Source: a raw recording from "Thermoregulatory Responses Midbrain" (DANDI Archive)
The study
The authors warm larval zebrafish, presumably head-fixed, with a laser whose power follows a random wave, imaging neuronal calcium plane by plane and tracking the tail, to study thermoregulatory responses in the midbrain.

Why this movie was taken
It is one of many routine recordings, not chosen for what it shows. The fish is 5 days old, mitfa-/-, with nuclear GCaMP6s in neurons (elavl3:H2B); each dot is a nucleus, brighter when calcium rises. The vglut2a-mCherry channel is not shown. Left: fluorescence. Right: smoothed rise above each pixel's 30th percentile, scaled by photon noise; speckle is noise, and movement or focus drift can show. One horizontal two-photon plane, labelled dorsal midbrain, may include cerebellum and hindbrain. 0 to 490.3 s, 168 frames, each averaging 7 raw frames (about 2.9 s), so fast events are blurred. Pixels 1.04 µm. Rigid drift correction; bleaching uncorrected; orientation may be rotated or mirrored. The first seconds may reflect scan onset. Temperature climbs from 22.1 °C to 26.4 °C by 45 s, then fluctuates between about 24.4 °C (390 s) and 27.8 °C (120 and 480 s). Tail movement is sparse, at most 8% of any 10 s bin (110-120 and 180-190 s).

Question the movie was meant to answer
Does neuronal activity in this plane vary with temperature or tail movement, and if so where and when?

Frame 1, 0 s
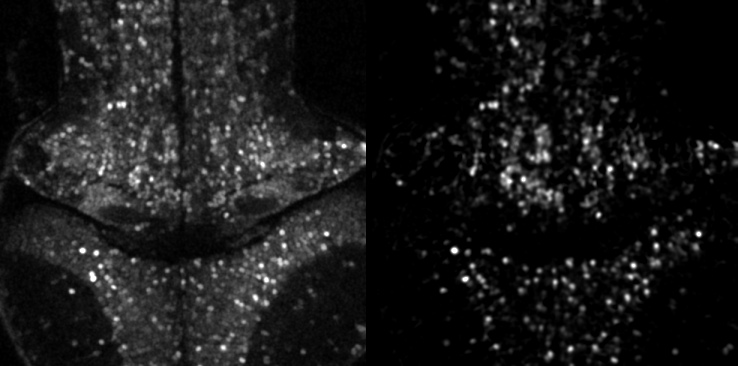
These neurons span the larva's midbrain-hindbrain border. The paired optic tecta fit the region where densely packed periventricular nuclei flank two large, nucleus-poor areas, probably tectal neuropil, where retinal axons meet tectal dendrites. Beyond the curved dark gap, the broad band is probably cerebellum with anterior hindbrain, narrowing into hindbrain along the midline. That places the tail end beyond the narrow part.

Tectal neurons normally turn visual input into orienting commands, while cerebellar and hindbrain circuits shape and drive swimming. In other larval zebrafish work, heat signals from trigeminal sensory neurons reach hindbrain cells that encode temperature level or its change and bias swimming. Here, fluctuating laser heat tests whether such signals appear in this plane, or whether neurons instead follow tail movements. Nuclear GCaMP6s reports calcium slowly, so it shows sustained activity better than single spikes.

At about 22 °C, just as warming begins, many neurons already sit above their own baseline: scattered single tectal cells, and clustered cells in the cerebellar-hindbrain band, more strongly on one side of the midline. This may be spontaneous activity or a response to scan onset, and unbleached indicator could inflate it. One frame cannot assign it to heat.

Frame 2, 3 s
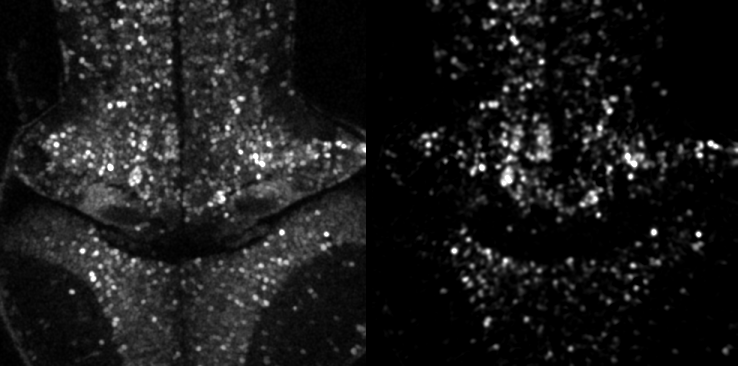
Cerebellar and anterior hindbrain neurons gain calcium on both sides of the midline, while many scattered tectal neurons fall back toward baseline. The gain is local: two compact clusters brighten in the band near its tectal border, one on each side, along with groups of nuclei farther out in both lateral wings. Cells beside them barely change, and a row of already bright hindbrain nuclei holds steady, so a whole-plane shift is unlikely, though slight settling of focus could contribute.

Neighbours rising together suggests shared input, perhaps to granule cells, which in zebrafish cerebellum receive mossy-fibre sensory and motor signals; the nuclear label cannot identify them. The falling tectal cells probably show slow calcium decay after activity at or before scan onset, when the imaging light may itself be a visual stimulus. Early warming could drive the cerebellar gain, but so could scan onset, and three seconds cannot separate them.

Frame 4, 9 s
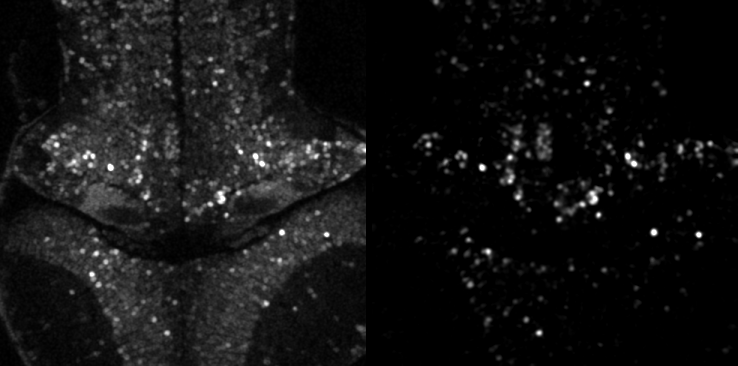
Most of the neurons active at the start are quieting while the fish keeps warming. Calcium falls steadily from 3 to 9 s across hindbrain and tectum, so for most cells the early activity does not simply follow rising temperature. A brief response to scan onset, followed by slow clearance of nuclear calcium, is the likelier cause, though early bleaching or focus settling could add to the decline.

The loss is uneven. Of the two cerebellar clusters near the tectal border, one fades markedly while the other stays high, which weakens my suggestion that the same input drove both. Columns of nuclei beside the midline dim more slowly than the scattered hindbrain cells around them, and a few lateral cells and two outer tectal cells stay bright, probably because they are still firing. A lone hindbrain cell brightens by 6 s and stays up, and a tectal cell joins by 9 s. These could be heat-driven or spontaneous; later temperature swings must decide.

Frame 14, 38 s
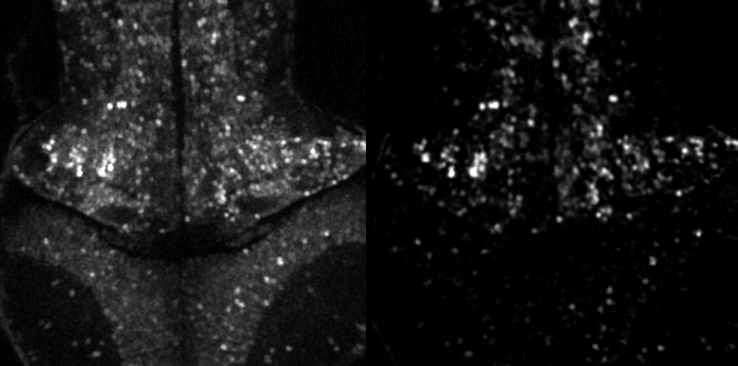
Hindbrain and cerebellar neurons first go on quieting, then many raise calcium together between 32 and 38 s. During the lull, the midline columns fade by about 23 s, supporting decay of an early response. Outer cerebellar cells instead gain calcium: small groups in both lateral wings brighten at about 21 s, as warming steepens to roughly 0.1 °C per second, and the group on one side stays up. That makes warming a plausible drive for them, although one rise cannot separate it from other inputs. The opposite medial cluster persists and recruits dimmer neighbours.

The late rise is much faster and is bilateral, running along the hindbrain and into both cerebellar wings. A short row of hindbrain cells lights up strongly, with one cell at roughly the mirrored position across the midline; most of the tectum stays low. The tail moves for 4% of the time from 30 to 40 s, after none before, so this coordinated recruitment probably accompanies a swim; warming could still have prompted it. Tissue edges appear in the calcium-rise map and some tectal nuclei change, so movement or a focus shift probably contributes.

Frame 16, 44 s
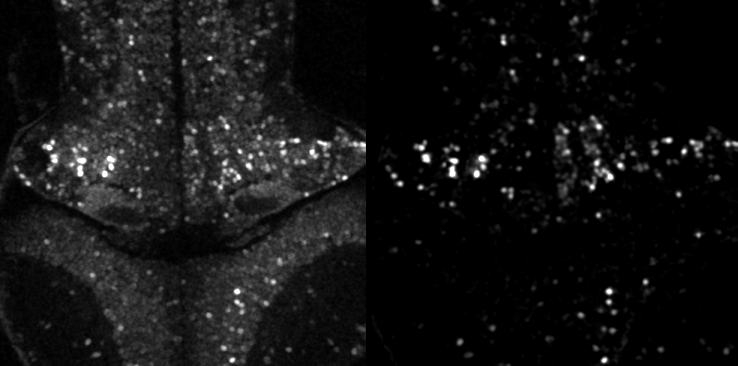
The broad hindbrain burst is collapsing while a smaller, one-sided population holds its calcium. The short row of hindbrain cells and its mirrored partner dim by 41 s and are nearly lost by 44 s, which argues against sustained coding of temperature, still rising toward 26.4 °C. Two columns in the anterior hindbrain-cerebellar region stay raised on one side, one flanking the midline and one farther lateral, without a matching pair opposite. In other larval zebrafish, an anterior hindbrain circuit sustains activity on one side for seconds and biases turn direction; these columns could belong to it, but alternation between sides would be needed to support that.

Cells in both lateral wings also persist, probably under continuing drive. On the column side, a file of medial tectal neurons gains calcium by 41 s and stays raised. Tissue borders beside the tectum have changed and nuclei look sharper, so a focus shift probably exaggerated both the 38 s burst and its decline.

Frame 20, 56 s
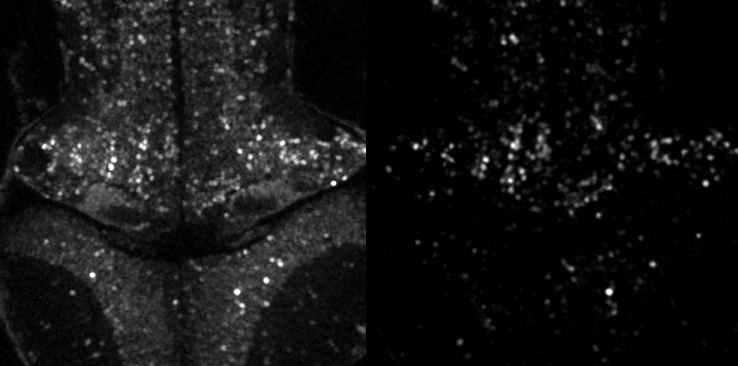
The anterior hindbrain-cerebellar region hands its activity from one side to the other, around a weak swim-like burst. The two columns raised at 44 s weaken by 47 s and have mostly broken up by 50 s. By 53 s two roughly mirrored columns, one beside the midline and one farther lateral, gain calcium across it, and they hold at 56 s while the first side stays low. At 53 s the short hindbrain row and its partner also rise modestly with the surrounding hindbrain, and the tail moves for 4% of the time from 50 to 60 s. The switch may therefore have come with a swim.

A focus shift would not readily produce this mirrored exchange, so it supports the turn-biasing circuit I suggested. In other larvae that circuit has medial glutamatergic and lateral, mainly GABAergic clusters on each side, probably mutually inhibiting (PMC4841782), and its persistence depends on water temperature (PMC10171858). One switch cannot show rhythm or heat dependence.

The strong lateral cerebellar groups on the newly active side dim as warming stalls, so they follow a different drive. Opposite, an arc of cells along the cerebellar neuropil brightens by 53 s; these may be granule cells receiving input from the switching circuit. The medial tectal file fades, leaving one cell strongly active.

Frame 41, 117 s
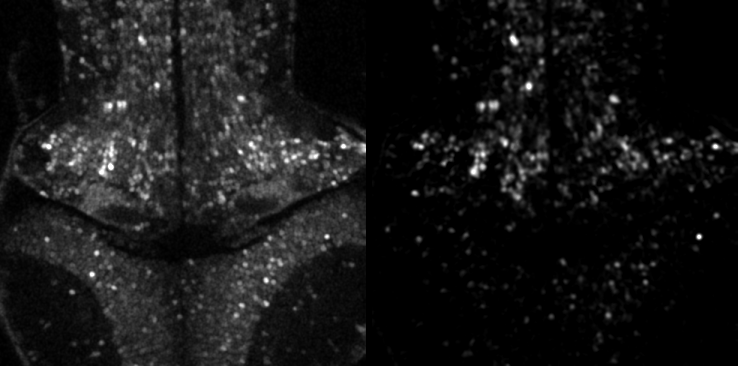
Hindbrain neurons fire three broad bursts, and the anterior hindbrain bias wavers between them. The paired columns raised at 56 s fade by 65 s, but re-form on the same side at 68-73 s, when the short row and its mirrored partner burst again. By 88 s a weaker medial column holds the calcium across the midline; with the next burst at 94-97 s it is strongly back on the first side. This strengthens the case for a mutually inhibiting, turn-biasing circuit, and shows that a switch can accompany a burst.

The row and its partner peak at about 69, 97 and 117 s. Each peak falls in a period with tail movement (4% at 60-70 s, 7% at 90-100 s, 8% at 110-120 s), supporting a swim-related role. They stay partly raised before the last burst. Nuclei smear along the body axis at 117 s, so movement inflates that rise, but they were sharp at 97 s.

Outer cells in both cerebellar wings follow a different signal. They brighten together at 79-85 s, as temperature jumps from 25.3 to 27.0 °C, and again at 115 s as it climbs toward its 120 s peak, in both cases before a burst. Repeated, bilateral and without a broad burst at 82 s, this points to a response to warming. One outer tectal cell, bright since about 70 s, ignores the bursts.

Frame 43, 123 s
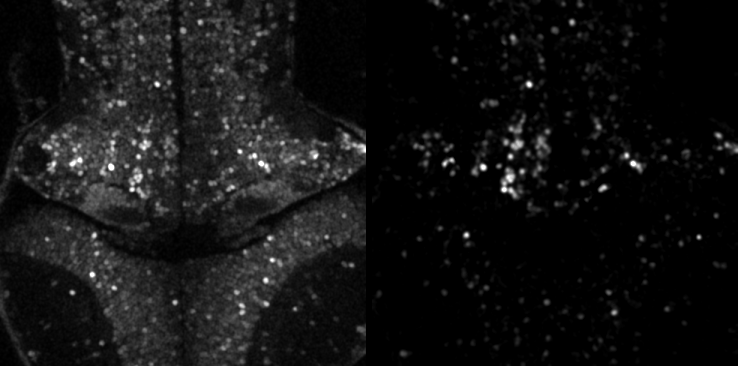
The swim-related hindbrain burst ends, leaving a one-sided anterior hindbrain population active. Nuclei are sharp again by 120 s and no tail movement is recorded after that, yet the short row and its mirrored partner still hold most of their calcium before falling to roughly a third of their peak by 123 s. That lag fits slow nuclear clearance after firing ends, and the fall just after the 27.8 °C peak further argues against coding of temperature level.

On the short row's side, one column beside the midline and one farther lateral stay raised with no matching pair opposite. Outlasting the burst, they behave like a persistent turn-biasing state rather than a swim command. Across the midline, a sparse arc along the cerebellar neuropil is raised by 120 s, repeating the opposite-side pairing seen at 56 s; this strengthens the idea of linked input, though not its route.

The outer wing cells that brightened at 115 s also dim by 123 s, although the water is near its hottest. They therefore probably respond to temperature rising, not to its level.

One near-midline hindbrain cell stays bright while a farther tailward one fades, so hindbrain cells do not share one drive. A tectal cell brightens by 120 s, and the long-active outer tectal cell weakens.

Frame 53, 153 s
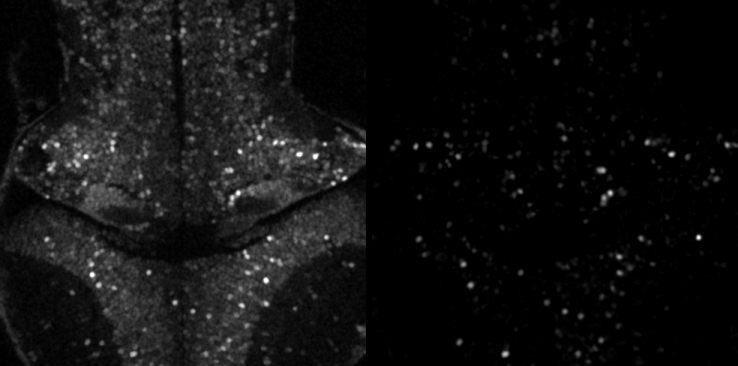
A compact assembly of tectal neurons fires together on one side while the one-sided anterior hindbrain state runs down and the water cools. The tectal cells, packed along the inner border of the neuropil on the side of the raised columns, begin gaining calcium by 129 s, peak at 132 s and are nearly back to baseline by 144 s. The opposite tectum shows only a fainter, more lateral group from about 135 s. In other larvae, compact groups of neighbouring tectal neurons fire spontaneously without visual input (PMC6021757), so this is probably such an assembly; a passing visual stimulus is possible.

The columns fade mostly by 129 s, recover briefly at 132 s and are at baseline by 138 s. No mirrored pair replaces them, so alternation is not obligatory. Cells along the cerebellar neuropil on the columns' side flare at 144 s and fade by 147 s, and a cluster across the midline is bright at 153 s. With both sets of columns low, this weakens the opposite-side pairing I proposed.

The outer wing cells that answered the earlier warming stay silent throughout this cooling, as expected if they need temperature to rise.

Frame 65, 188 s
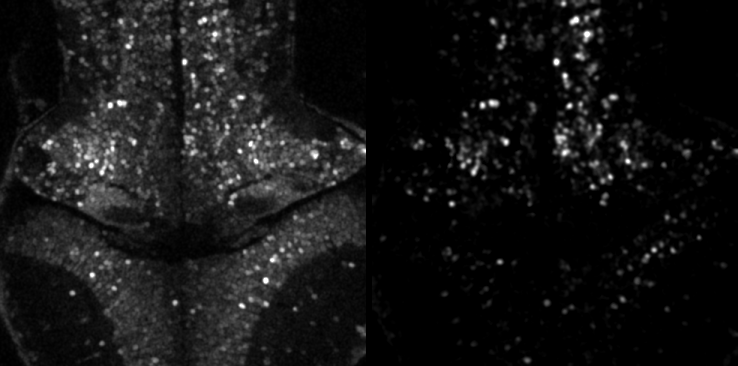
Hindbrain and cerebellar neurons are recruited into another broad burst, this time dominated by the side opposite the short row. The row and its mirrored partner climb slowly from about 176 s, while the rest of the hindbrain stays low, and reach full strength by 185-188 s, within the 180-190 s bout of tail movement. This match supports a swim-related role. The slow lead suggests preparatory drive or the small movements of the preceding 10 s (2% of the time). Nuclei remain distinct and the asymmetry is cell-specific.

Across from the row, a column beside the midline is already raised at 176-182 s, then strengthens with its lateral companion and a file of hindbrain cells extending tailward. The side chosen before the burst is thus the side that dominates it. The row fired at 117 s with columns on its own side, so it probably marks swimming rather than turn direction, while the columns may bias direction.

Beforehand, cells along the cerebellar neuropil opposite the row flare as a full arc at 156-159 s, vanish by 164 s and partly return at 167-170 s, without strong columns on the row's side, further weakening that pairing. The row-side wing gains calcium at about 170 s during a small warming, before the burst, suggesting separate drive.

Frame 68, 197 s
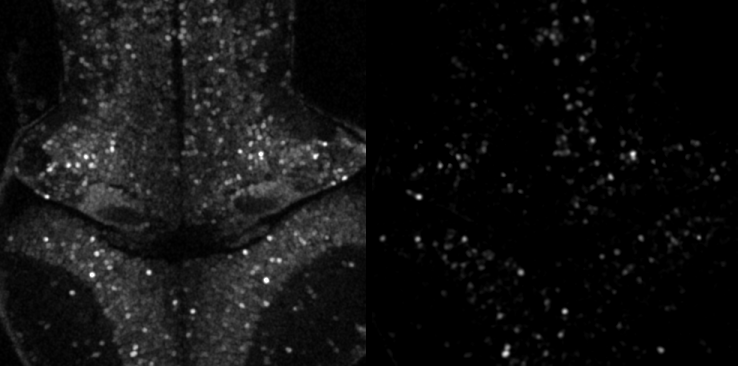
The swim-related burst ends, and the anterior hindbrain columns opposite the short row outlast it before running down too. The row and its mirrored partner dim sharply by 191 s and are essentially lost by 194 s, just after the 180-190 s movement bin. The column beside the midline stays clearly raised at 194 s and is weak by 197 s; its lateral companion thins to scattered cells. The same order followed the earlier movement bout, but with columns on the other side, which fits a swim signal plus a more persistent side bias, although different starting calcium levels could also affect the order.

A compact lateral cerebellar cluster on the row's side strengthens through 194 s as its surroundings fade, then drops by 197 s, so it probably has separate input.

The tectal file raised at 188 s weakens, while scattered tectal cells opposite brighten by 197 s. Cells along the cerebellar rim and near the hindbrain midline also appear then, so a slight focus shift may contribute, and I would not call this a new tectal assembly.

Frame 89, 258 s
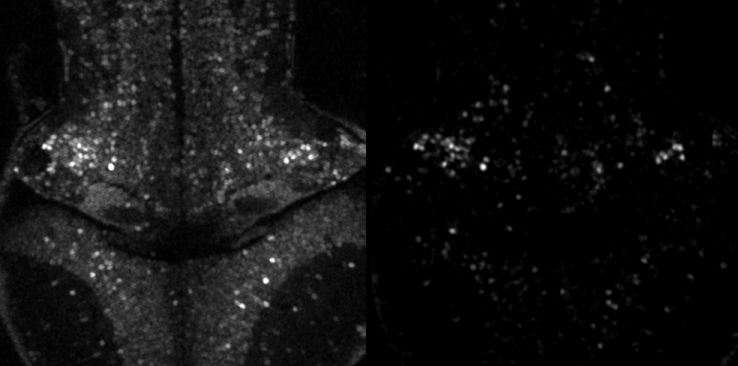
Activity shifts from the hindbrain columns to lateral cerebellar groups, which partly track warming. The column cells opposite the short row, still scattered at 197 s, largely fade by 206 s, and neither side regains a strong pair. Both wings are bright at 217 s. The row-side wing then falls by 229 s, while a tight cell group opposite stays high until 238 s and is lost by 247 s.

Outer wing cells brighten again at 244 s, mainly on the row's side, as temperature climbs from 25.2 to 26.1 °C, and in both wings at 258 s as a second rise begins. They dim between the two while the water stays warm. With the events at 82 and 115 s this makes a response to rising temperature likely. The long-lasting group opposite does not share it: it was active while the water cooled.

Scattered tectal neurons opposite the row brighten at 208 s. At 226-229 s a patch of posterior tectal neurons there fires, with a smaller group across the midline, and mostly fades by 232 s. The tail is recorded as still, so these are probably spontaneous assemblies. Diffuse hindbrain gains at 247-250 s come with slight tail movement (2%), but the short row barely rises, so I would not call them a swim burst.

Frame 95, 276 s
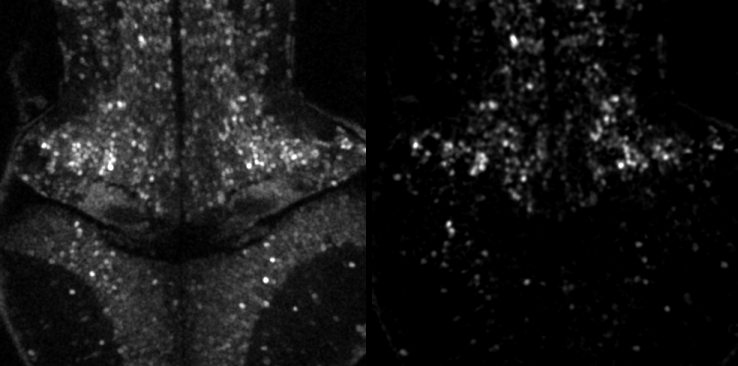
Hindbrain and cerebellar neurons enter another broad burst, but this time the short hindbrain row leads it. The row gains calcium by 264-267 s and is clear with its mirrored partner by 270 s, while most of the hindbrain stays low; widespread recruitment appears only at 276 s. The tail is recorded as still from 260 to 270 s and moves for 5% of the time from 270 to 280 s. Since slow nuclear calcium lags firing, the row was active before the swim, which suggests preparatory drive rather than a pure read-out of completed movement. At 276 s cells are active on both sides, with the stronger lateral band opposite the row. Faint tissue edges suggest that slight movement inflates the gain.

The anterior hindbrain shifts side before the burst: a medial column opposite the row is raised at 261-264 s, and by 270 s the one on the row's side has replaced it.

The outer wing cluster opposite the row falls by 264 s as the warming slows and recovers by 273 s, while the row-side group thins but persists. Cells along the cerebellar rim opposite the row rise at 264-270 s and then weaken. Tectal neurons mostly do not join, although a few row-side cells brighten, arguing against a uniform shift across the plane.

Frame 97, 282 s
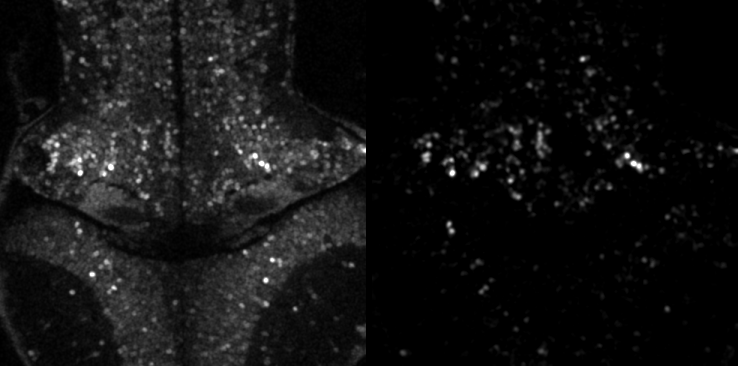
The broad hindbrain burst collapses and again leaves a one-sided anterior hindbrain state, now on the short row's side. The row and its mirrored partner are still high at 279 s and fall steeply by 282 s. Two columns, one beside the midline and one farther lateral, become distinct by 279 s and remain raised, with no matching pair opposite. The medial one was already raised at 270 s, so the burst deepened a bias that was forming and did not create it. As after earlier bursts the columns outlast the row, and their side has varied, supporting a turn-biasing state separate from the swim-related signal.

The stronger lateral band at 276 s lay opposite these columns, so which wing dominates a burst does not predict the column side. That band thins to a tight trio of cells, probably with continuing drive of their own. A lone hindbrain cell opposite the row also rises by 279 s and persists. A faint tectal patch opposite the row appears at 279 s and weakens; with nuclei sharp, it may be a small spontaneous assembly.

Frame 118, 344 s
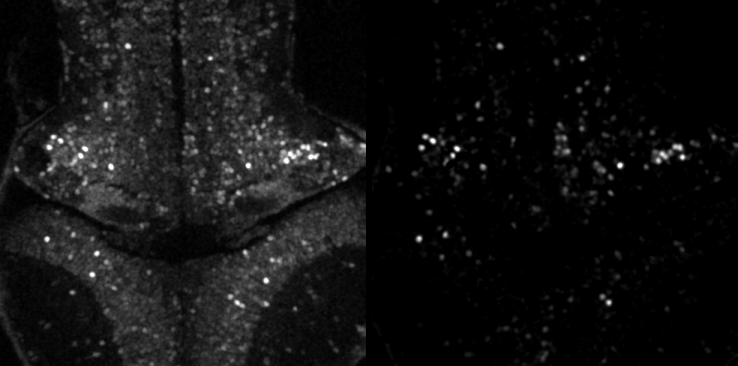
A tectal assembly on the short row's side fires at 305 s, and a broad hindbrain burst follows at 308 s. Neighbouring tectal cells rise from near baseline within one 3 s step, to about 60% above it as a patch, while the opposite tectum stays quiet; a looser group nearer the tectal midline joins. The row and its mirrored partner then rise at 308 s, and the tail moves for 4% of the time from 300 to 310 s. In other larvae, some spontaneous tectal assemblies precede tail flips (PMC6021757), so this one may have helped trigger the swim, though one sequence could be chance.

The row-side columns, weak at 294 s, are raised by 305 s and through the burst. They stay up until about 320 s, after the row has faded, then run down by 329 s. A medial column opposite takes over from 329 s and peaks at 341 s, without a broad burst, so the circuit can switch sides on its own. A loose patch of tectal neurons opposite the row brightens at 320 s and fades by 326 s, probably another assembly.

The lateral trio fades by 294 s. Outer cells in both wings are quiet during the cooling to 305 s, rise at about 311 s as temperature recovers, and are strongly active at 344 s as it climbs from 26.4 toward 27.3 °C. This again follows warming.

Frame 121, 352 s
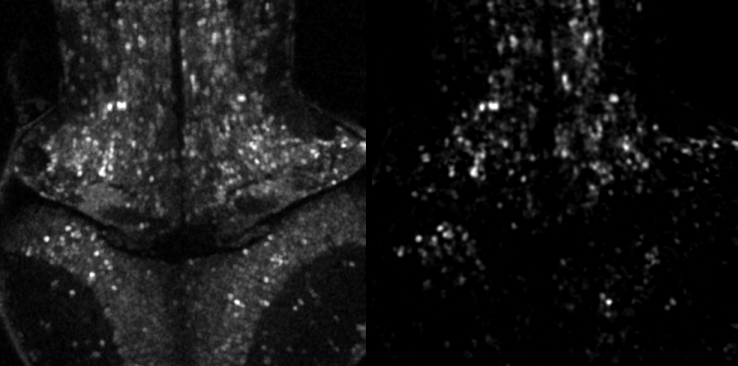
A tectal assembly fires first, and a broad hindbrain burst follows within about 3 s, as happened at 305-308 s. By 349 s a compact group of posterior tectal neurons on the short row's side has risen from near baseline. The opposite tectum has no equivalent patch, and nuclei are still sharp, so movement is an unlikely cause. In other larvae, some spontaneous tectal assemblies precede tail flips, and those before turns lie almost always in the tectum opposite the turn (PMC6021757), so this assembly may have helped trigger the burst. A second sequence in the same part of the same tectum makes chance less likely, but the similar tectal event at 132 s led to none, so any link is not obligatory.

At 352 s the row and its mirrored partner join widespread recruitment. Hindbrain nuclei smear along the body axis and the tail moves for 6% of the time from 350 to 360 s, so the fish swam and the rise is inflated. The row was only slightly raised at 349 s, so its long lead at 276 s is not a constant feature. The columns opposite the row had been weakening before the burst; now cells on both sides are raised, leaving side bias unclear. The tight lateral cerebellar cluster fades by 349 s, before the burst, as warming slows toward its 350 s peak.

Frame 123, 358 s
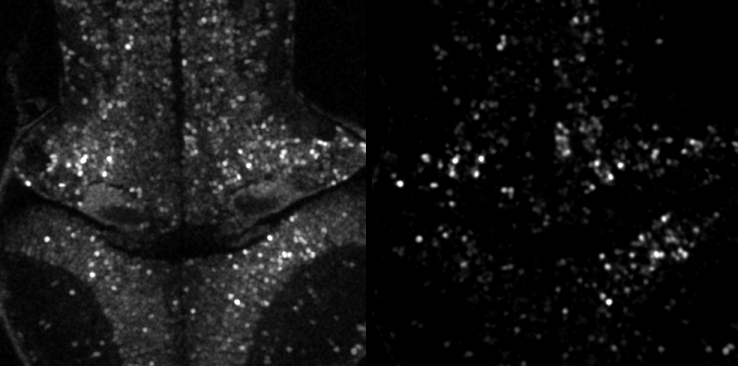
The broad hindbrain burst ends and uncovers an anterior hindbrain bias opposite the short row. The row and its mirrored partner dim by 355 s and are nearly lost by 358 s, as is a file of near-midline hindbrain cells. The medial column and its lateral companion become distinct by 355 s and stay raised, with no matching medial column on the row's side. This settles the side left unclear at 352 s: the bias matches that at 344 s, so this burst did not reverse it, and the lateral companion is now recruited too.

Tectal activity also crosses the midline. The row-side assembly fades to a few cells, while a compact group at a roughly mirrored position rises from weak, scattered activity at 355 s to strong activity at 358 s. Nuclei are sharp, making movement an unlikely cause. Following the burst, the second assembly could reflect visual feedback from moving, or a spontaneous event released as its counterpart quiets; tectal assemblies compete in other larvae. Scattered cells in both cerebellar wings remain active, probably with separate drive.

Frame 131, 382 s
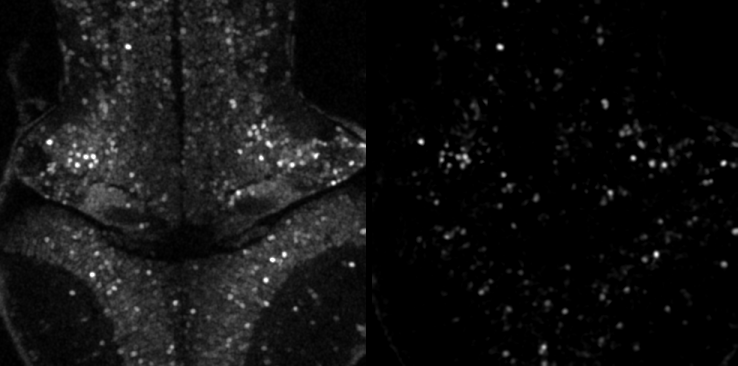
The tectal assembly opposite the short row runs down, and the anterior hindbrain bias on that side follows without handing over to its counterpart. Most assembly cells dim steadily from 358 s and are near baseline by 373 s, a pace that fits firing having stopped while nuclear calcium clears. A few cells flare at 379 s, mostly fading by 382 s, so the assembly as a whole does not re-form.

The medial column weakens by 367 s, partly recovers at 370-373 s and is weak by 382 s. That recovery suggests renewed drive rather than simple decay, though a small focus shift could mimic it. No matching column emerges across the midline, so again a side can go quiet without a switch.

The outer wing cells that fired during earlier warming are nearly silent while the water cools from about 27 to 25 °C. Other lateral cerebellar cells persist on the row's side, and opposite it a cell near the wing's outer tip becomes strongly active by 376 s. That tip cell also fired in the cool stretch around 200-245 s, so it may be driven by cool water. Wing cells thus probably differ in thermal preference. No broad burst appears and the tail is still; cooler water may favour quiet, but one cooling phase cannot show it.

